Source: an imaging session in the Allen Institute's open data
# A flick of the eye revives a visual cortex's response to familiar pictures

For an hour, a mouse with nothing to earn sat in front of eight photographs that it knew well. The excitatory cells in the upper layers of its primary visual cortex barely stirred, on average, at each flash. About six times a minute, however, the mouse flicked its eye sideways, and the picture it then met evoked about three times the usual activity. The cells also signalled which way the eye had gone. They went on signalling where it pointed, for ten seconds and more, even when the screen was blank.

Other cells fired mainly when the pictures were absent, and running could either lift the circuit or quieten it. The pictures remained the strongest measured influence on the cells, but the response to them depended on what the animal was doing.

## The circuit and the experiment

Layer 2/3 of primary visual cortex receives signals from the eye by way of the thalamus and layer 4, and sends its output to higher visual areas. Its pyramidal cells fire sparsely, under strong local inhibition. Their upper dendrites also collect feedback from other cortical areas and input from the pulvinar, a thalamic nucleus linked to the midbrain centres that direct gaze. These cells are therefore placed to combine the retinal image with news of the animal's own movements.

This Allen Institute session followed 458 excitatory cells, 175 µm deep, in a patch of about 400 by 350 µm in a five-month-old male mouse. The cells made GCaMP6s, a slow, sensitive protein that brightens when spikes let calcium in. Large calcium transients, which probably mark bursts, came only 1.5 times a minute in the median cell. The neuropil, the mesh of axons and dendrites between the cell bodies, gave a second, pooled view of local activity.

The mouse had been trained to lick when a picture changed and had met these pictures in 21 earlier sessions. On this day it watched passively, without reward. Each picture appeared for a quarter of a second, followed by half a second of grey. The picture changed 352 times, and 173 scheduled flashes were omitted. Five minutes of blank grey screen came before and after. The head was fixed, but the mouse could run on a disc, and did so for 13% of the hour. All the measurements below come from this one session; other work is named as such.

## A few cells carry the pictures strongly, and many weakly

About two thirds of the cells (315) distinguished the pictures better than chance, but mostly by a hair. In the typical selective cell, picture identity explained 1% of the variation in its brief, noisy response to a flash. It explained more than 10% in only 17 cells. From these responses the whole population identified a single flash 79% of the time, against a chance level of 12.5%. The best 20 cells alone reached 77%, and the other 438 together reached 51%. The weak majority still held a good deal: with responses followed for half a second, past the picture's disappearance, it reached 86% and the whole population 95%.

Picture-driven cells responded about 45% more strongly when their preferred picture first appeared than after many repeats. That advantage was mostly gone by the second flash. One omitted flash restored it in full, although the same picture then returned. Short-lived adaptation, perhaps depression of the incoming synapses, would explain both effects without any special detector of change.

## A saccade boosts the next picture and signals its own direction

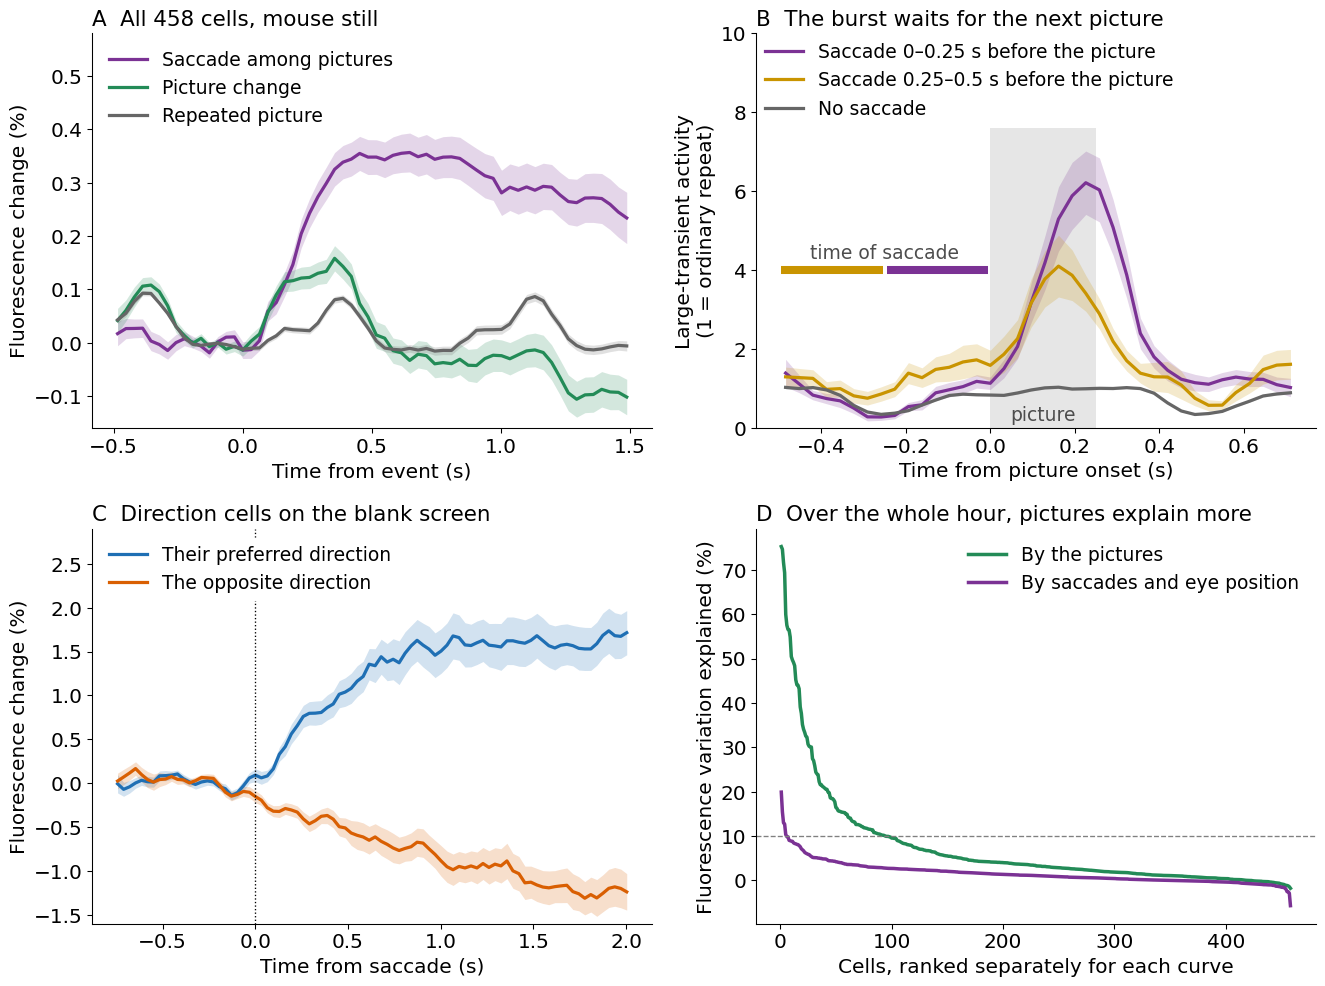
Over the 75-minute session the mouse made 475 saccades, rapid sideways jumps of the eye that typically moved the pupil by a little over a third of its resting diameter. They showed no clear tie to picture changes or omissions. To keep running out of the comparison, consider the 163 well-separated saccades made while the mouse sat still in front of the pictures.

Within half a second of such a saccade, fluorescence rose by about 0.3%, averaged over all cells. A picture change raised it by 0.12% and a repeated picture by 0.05% (panel A; shading in all figures is the standard error). These averages are small because most cells stay silent on any one occasion. A median of 13 cells gave a large transient after a saccade, against four after a flash. About a fifth of the cells were reliably excited after saccades and about ten cells were suppressed.

Most of this burst needed a picture. When the eye jumped during a grey gap, the burst waited for the next flash and peaked about 0.2 s after it appeared (panel B). That flash evoked 3.7 times the large-transient activity of an ordinary repeat, and the boost had largely gone one flash later. On the blank screen, saccades in the still mouse raised fluorescence by only 0.16% and added few large transients.

A saccade moves the picture onto receptive fields that have not adapted to it, which probably explains part of the boost. A brief rise in arousal may add to it. The 43 saccades that were not followed by pupil dilation, mostly in the less effective direction, gave only 0.14%.

Direction mattered to 94 cells (21%). Of these, 29 preferred one direction and 65 the other; they are called 1 and 2 here because which was towards the nose was not established. The population pattern gave the correct direction for all 163 saccades, each judged by a readout built from other saccades. This signal did not need a picture: the same readout was right for 54 of 55 saccades on the blank screen. There, the cells rose for their own direction and fell for the opposite one (panel C). New directional activity became detectable about 0.1 s after the eye moved and was clearest at 0.3 s.

Tissue movement is a serious rival explanation. The brain shifted by about a micrometre with each saccade, and that shift itself revealed the direction 98% of the time. Yet the cells still gave the direction 99% of the time once the effect of measured motion was removed. Large calcium transients alone, which such small shifts are unlikely to imitate, gave 87%.

Other work supplies a likely source. Miura and Scanziani (Nature, 2022) showed that the pulvinar sends a direction-specific saccade signal to the upper layers of mouse visual cortex, and that cortical saccade responses survive silencing of the retina. Their electrodes found activity that began before the movement, a lead that the slow indicator used here could have missed.

Saccades were rare, however, and flashes constant. Over the hour, the pictures explained 7% of the average cell's fluctuation in fluorescence, which builds up across repeats, while saccades and eye position together explained under 2%. By this measure the pictures explained more than a tenth in some 90 cells, and the eye in five (panel D).

## The cells keep reporting where the eye points

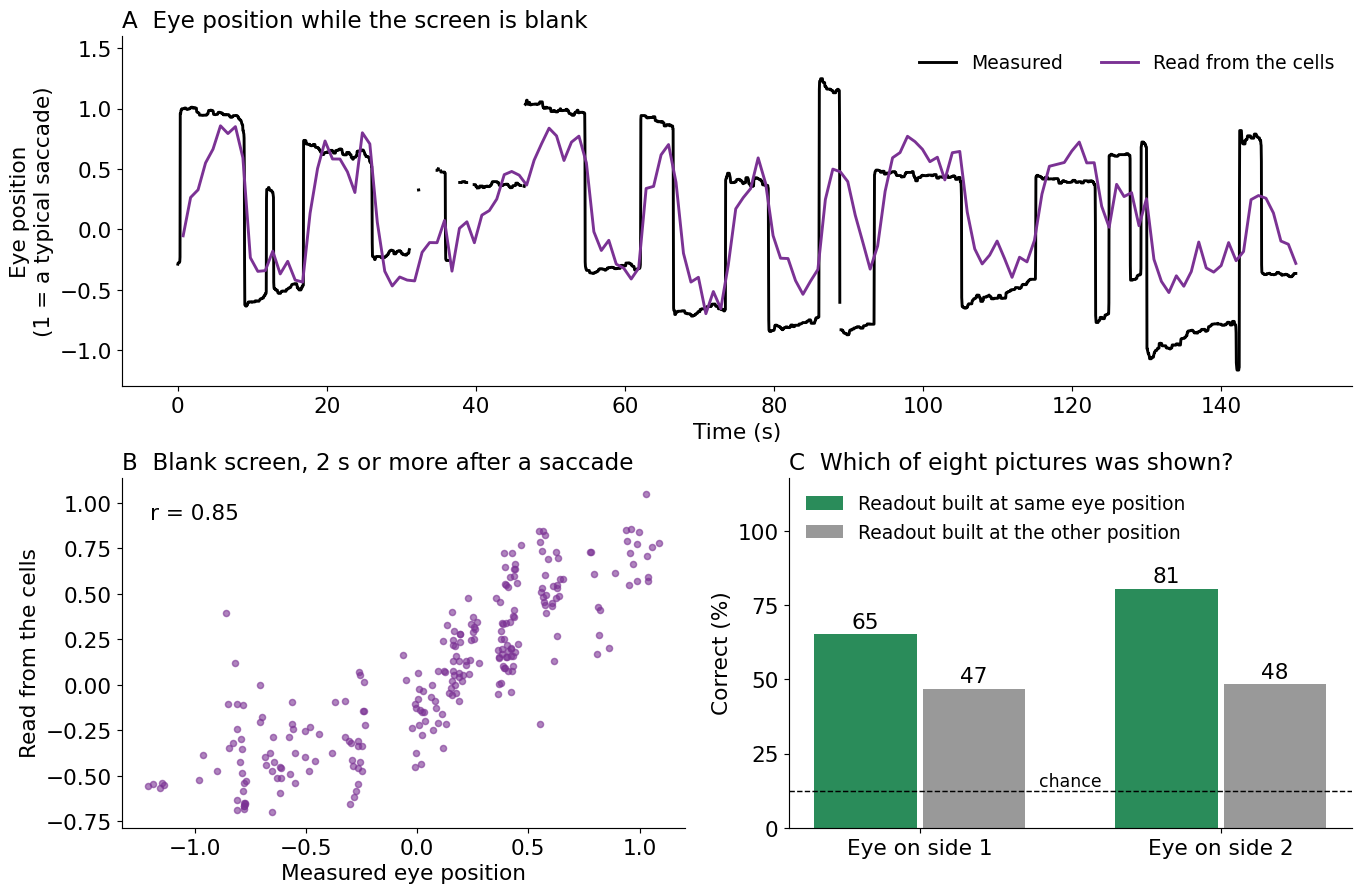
The activity did not end with the movement. While the eye rested between saccades, 107 cells (23%) were more active at some eye positions than at others, with 84 favouring side 2 and 23 favouring side 1. During the pictures this is expected, since moving the eye puts a different part of each picture on a cell's receptive field.

The surprise is that the same pattern held with no picture at all. A readout of eye position built only from the picture hour tracked the eye on the blank screen with a correlation of 0.85 (panels A and B). Shifting the two records against each other in time never gave more than 0.24. The match was equally good in the blank periods before and after the pictures, an hour apart. It was still 0.84 more than ten seconds after the last saccade, far too late to be the indicator's afterglow. Allowing for pupil size, sideways tissue motion and drift left it at 0.82. The tissue did stay slightly displaced with the eye, and shifts in depth went unmeasured, so the 0.66 from large transients alone is the safer figure.

The signal was spread thinly. Only ten cells showed it convincingly on their own in the few blank minutes available, but 79% of the 107 kept their preferred side. Cells that preferred a saccade direction also tended to prefer the side on which it left the eye. Part of the direction signal is therefore probably a step from one position signal to another.

The source is open. The cortex might receive a copy of the command that holds the eye in place, or feedback from the eye muscles. The signal might instead concern the neck, since head-fixed mice try to turn their heads when they make saccades (Zahler and colleagues, eLife, 2021). It might also be visual after all, because a grey monitor has edges and shading that move across the retina. Recording in darkness would test that last possibility.

## The picture code shifts when the eye does

Knowing eye position would be useful, because the same picture evoked a different pattern on each side. With the eye in the same range of positions, the population identified the picture on 65% of flashes on side 1 and 81% on side 2. A readout built on the opposite side, about one saccade away, managed only 47% and 48% (panel C above).

The 47 most selective cells showed the same thing individually. Their ranking of the eight pictures repeated with a median correlation of 0.79 at the same eye position and 0.61 across positions. Pupil size was nearly equal on the two sides, and both sides were visited throughout the hour.

This is what small receptive fields fixed to the retina should produce. Even after weeks of familiarity, these cells' description of the pictures was only partly independent of gaze. It also means that some of their apparent unreliability was a response to an image that had moved.

## Cells that fire at omissions are cells that prefer a blank screen

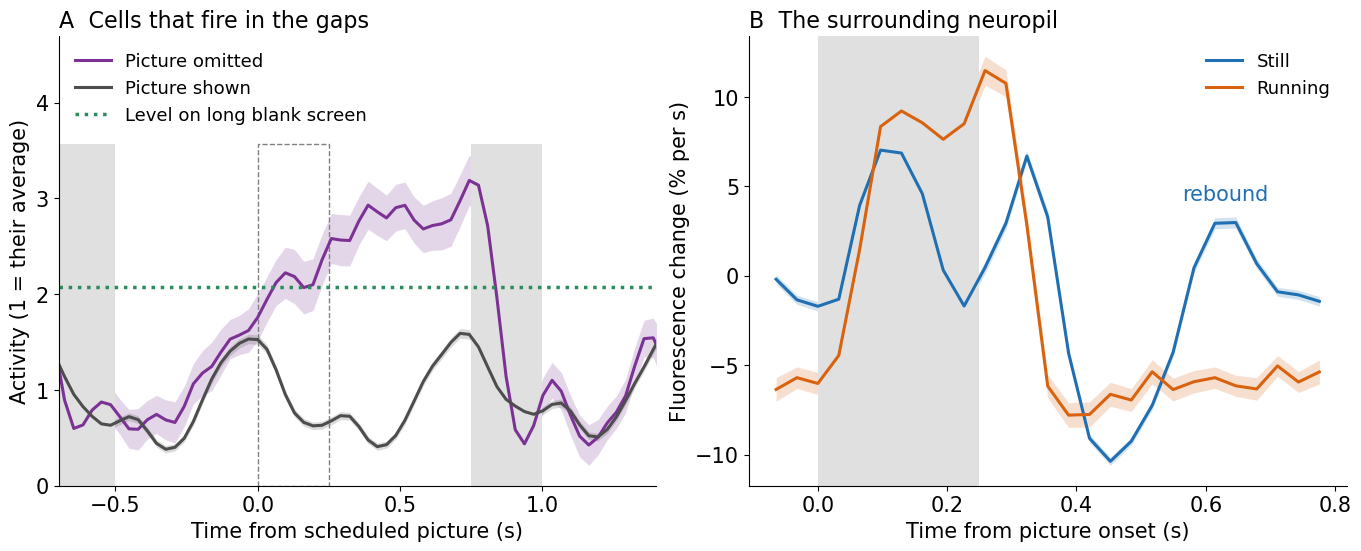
When a flash was omitted in the still mouse, 46 cells (10%) became more active and 20 became less active. In the latter part of the lengthened gap, the most strongly activated cells reached at least three times their level at the same point of an ordinary cycle, measured on omissions other than those used to pick them.

This could be read as a signal of surprise, but the timing argues otherwise (panel A; grey bars are pictures and the dashed box is the one that may be omitted). These cells began to climb in ordinary gaps too, about a quarter of a second before the next picture was due. The picture then cut them off. When it failed to come, they kept climbing, with no clear step at the missed moment, until the following picture shut them down.

The long blank periods, in which no flash was imminent, point the same way. Of the 46 cells, 42 were more active there than during the picture hour, compared with about half of the other cells. As a group they at least doubled their activity. Largely because of them, the still mouse's population produced 36% more large-transient activity in front of a blank screen than in front of the pictures.

The simplest account is that each picture recruits inhibition that holds these cells down, and that they escape as it fades. One result leaves room for more: during an omission they overshot their steady blank-screen level by 40% or more. Either rebound or expectation could cause that.

In other mice performing this task, VIP interneurons ramp up between familiar pictures and through omissions, whereas such ramps were rare in excitatory cells (Garrett and colleagues, eLife, 2020). Electrode recordings have since found uninterrupted ramps through omissions in visual cortex (Nitzan and Buzsáki, Science Advances, 2025). The ramps here depended on state. On the 21 omissions during running, these cells reached less than 40% of the activity that they reached in the still mouse.

## The resting circuit rebounds after each flash

In the still mouse, one flash produced three pulses of activity, seen most clearly in the neuropil (panel B above). The first came about 0.1 s after the picture appeared. The second came at 0.32 s, just after it vanished. A deep trough followed, and then a third pulse at 0.63 s, when nothing on the screen had changed. The cell bodies showed the same three pulses on average, and the neuropil pattern held in every quarter of the hour.

During running, the first two pulses merged into one sustained response and the rebound disappeared. Neuropil fluctuations at 3 to 5 cycles per second had 3.6 times more power in the still mouse than in the running mouse, and 4.6 times more than on the blank screen.

Familiar stimuli are known to evoke oscillations near five cycles per second in mouse visual cortex (Gao, Lim and Chubykin, Journal of Neuroscience, 2021). A plausible mechanism here is inhibition followed by rebound in the loop between thalamus and cortex, which arousal would suppress. But the flash timing itself favours a rhythm of four per second, and the average response did not go on ringing through omissions. The evidence supports a damped rebound more than a self-sustaining rhythm.

## Running gives a surge that fades, and quietens a blank-screen cortex

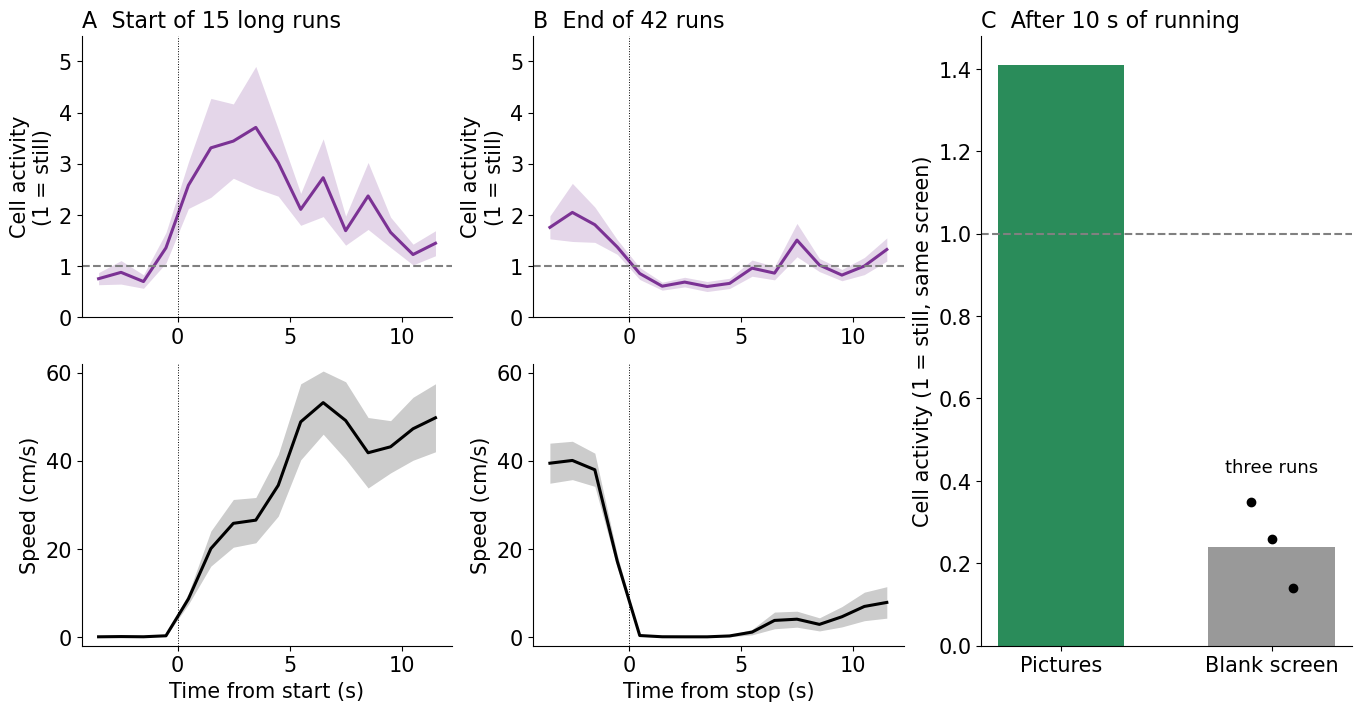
Over the picture hour, running raised activity in 114 cells (25%) and lowered it in 78 (17%). The population did not simply follow speed. In 15 long runs, large-transient activity reached 3.5 times the still level during seconds 1 to 4. By seconds 8 to 12 it had fallen to 1.7 times, although speed had risen from 24 to 46 cm/s and the pupil had widened further (panel A). Discounting glow from the neuropil lowers these ratios to about 2.3 and 1.2. The cells showed the decline in 11 of the 15 runs and the neuropil in all 15.

A saccade fell within half a second of 59% of the 46 starts from complete rest, but the surge was just as large when the second after each saccade was left out.

After the mouse stopped, activity dropped to 64% of the usual still level for several seconds, while the pupil remained about a quarter wider than at rest (panel B). A wide pupil could thus accompany either high or low activity.

The effect of prolonged running depended on the screen (panel C). More than ten seconds into a run, activity was up to 1.4 times the still level with pictures, but only 0.24 times the still level on the blank screen. That second figure rests on just three runs, though all three agreed. Both the gap-preferring cells and the rest were suppressed.

Running is well known to strengthen visual responses in mice, and here picture identification rose from 78% in the still mouse to 86% during running. A reasonable guess is that a brief release from inhibition at the start of a run gives way to stronger steady inhibition, which removes background firing while letting visual input through.

## Neighbours do different jobs

None of these roles formed a patch. Cells within 40 µm of one another were no more alike than chance in their preference for saccade direction, eye position, omissions or running, with correlations between −0.03 and 0.02. Their picture preferences were also almost unrelated, correlating at 0.02, whereas a selective cell agreed with itself across trials at 0.64.

Neighbours did share slightly more of their moment-to-moment fluctuation. With the common neuropil signal removed, correlations averaged 0.05 within 20 µm, 0.016 at 20 to 40 µm and about 0.002 beyond that. So short a range could reflect light leaking between adjacent cells, and large transients showed a much gentler decline with distance. The intermingling suggests that a cell's role comes from the particular inputs it selects, since its neighbours sit among the same axons and behave differently.

## How far this reaches

This is one plane of cortex in one unrewarded mouse. Pictures might drive the cells harder if they were new or earned water, and the session cannot separate familiarity from disengagement.

The circuit also changed over the hour. Responses to repeated pictures fell by about half from the first quarter to the last, and responses to changes and after saccades by about two thirds. Resting brightness fell only 3%, and the gap-preferring cells did not weaken. Meanwhile the resting pupil widened by a sixth and the mouse ran twice as much, so habituation cannot be separated from a slow change of state or of focus. In every quarter of the hour, the population rose more after a saccade than after a change of picture.

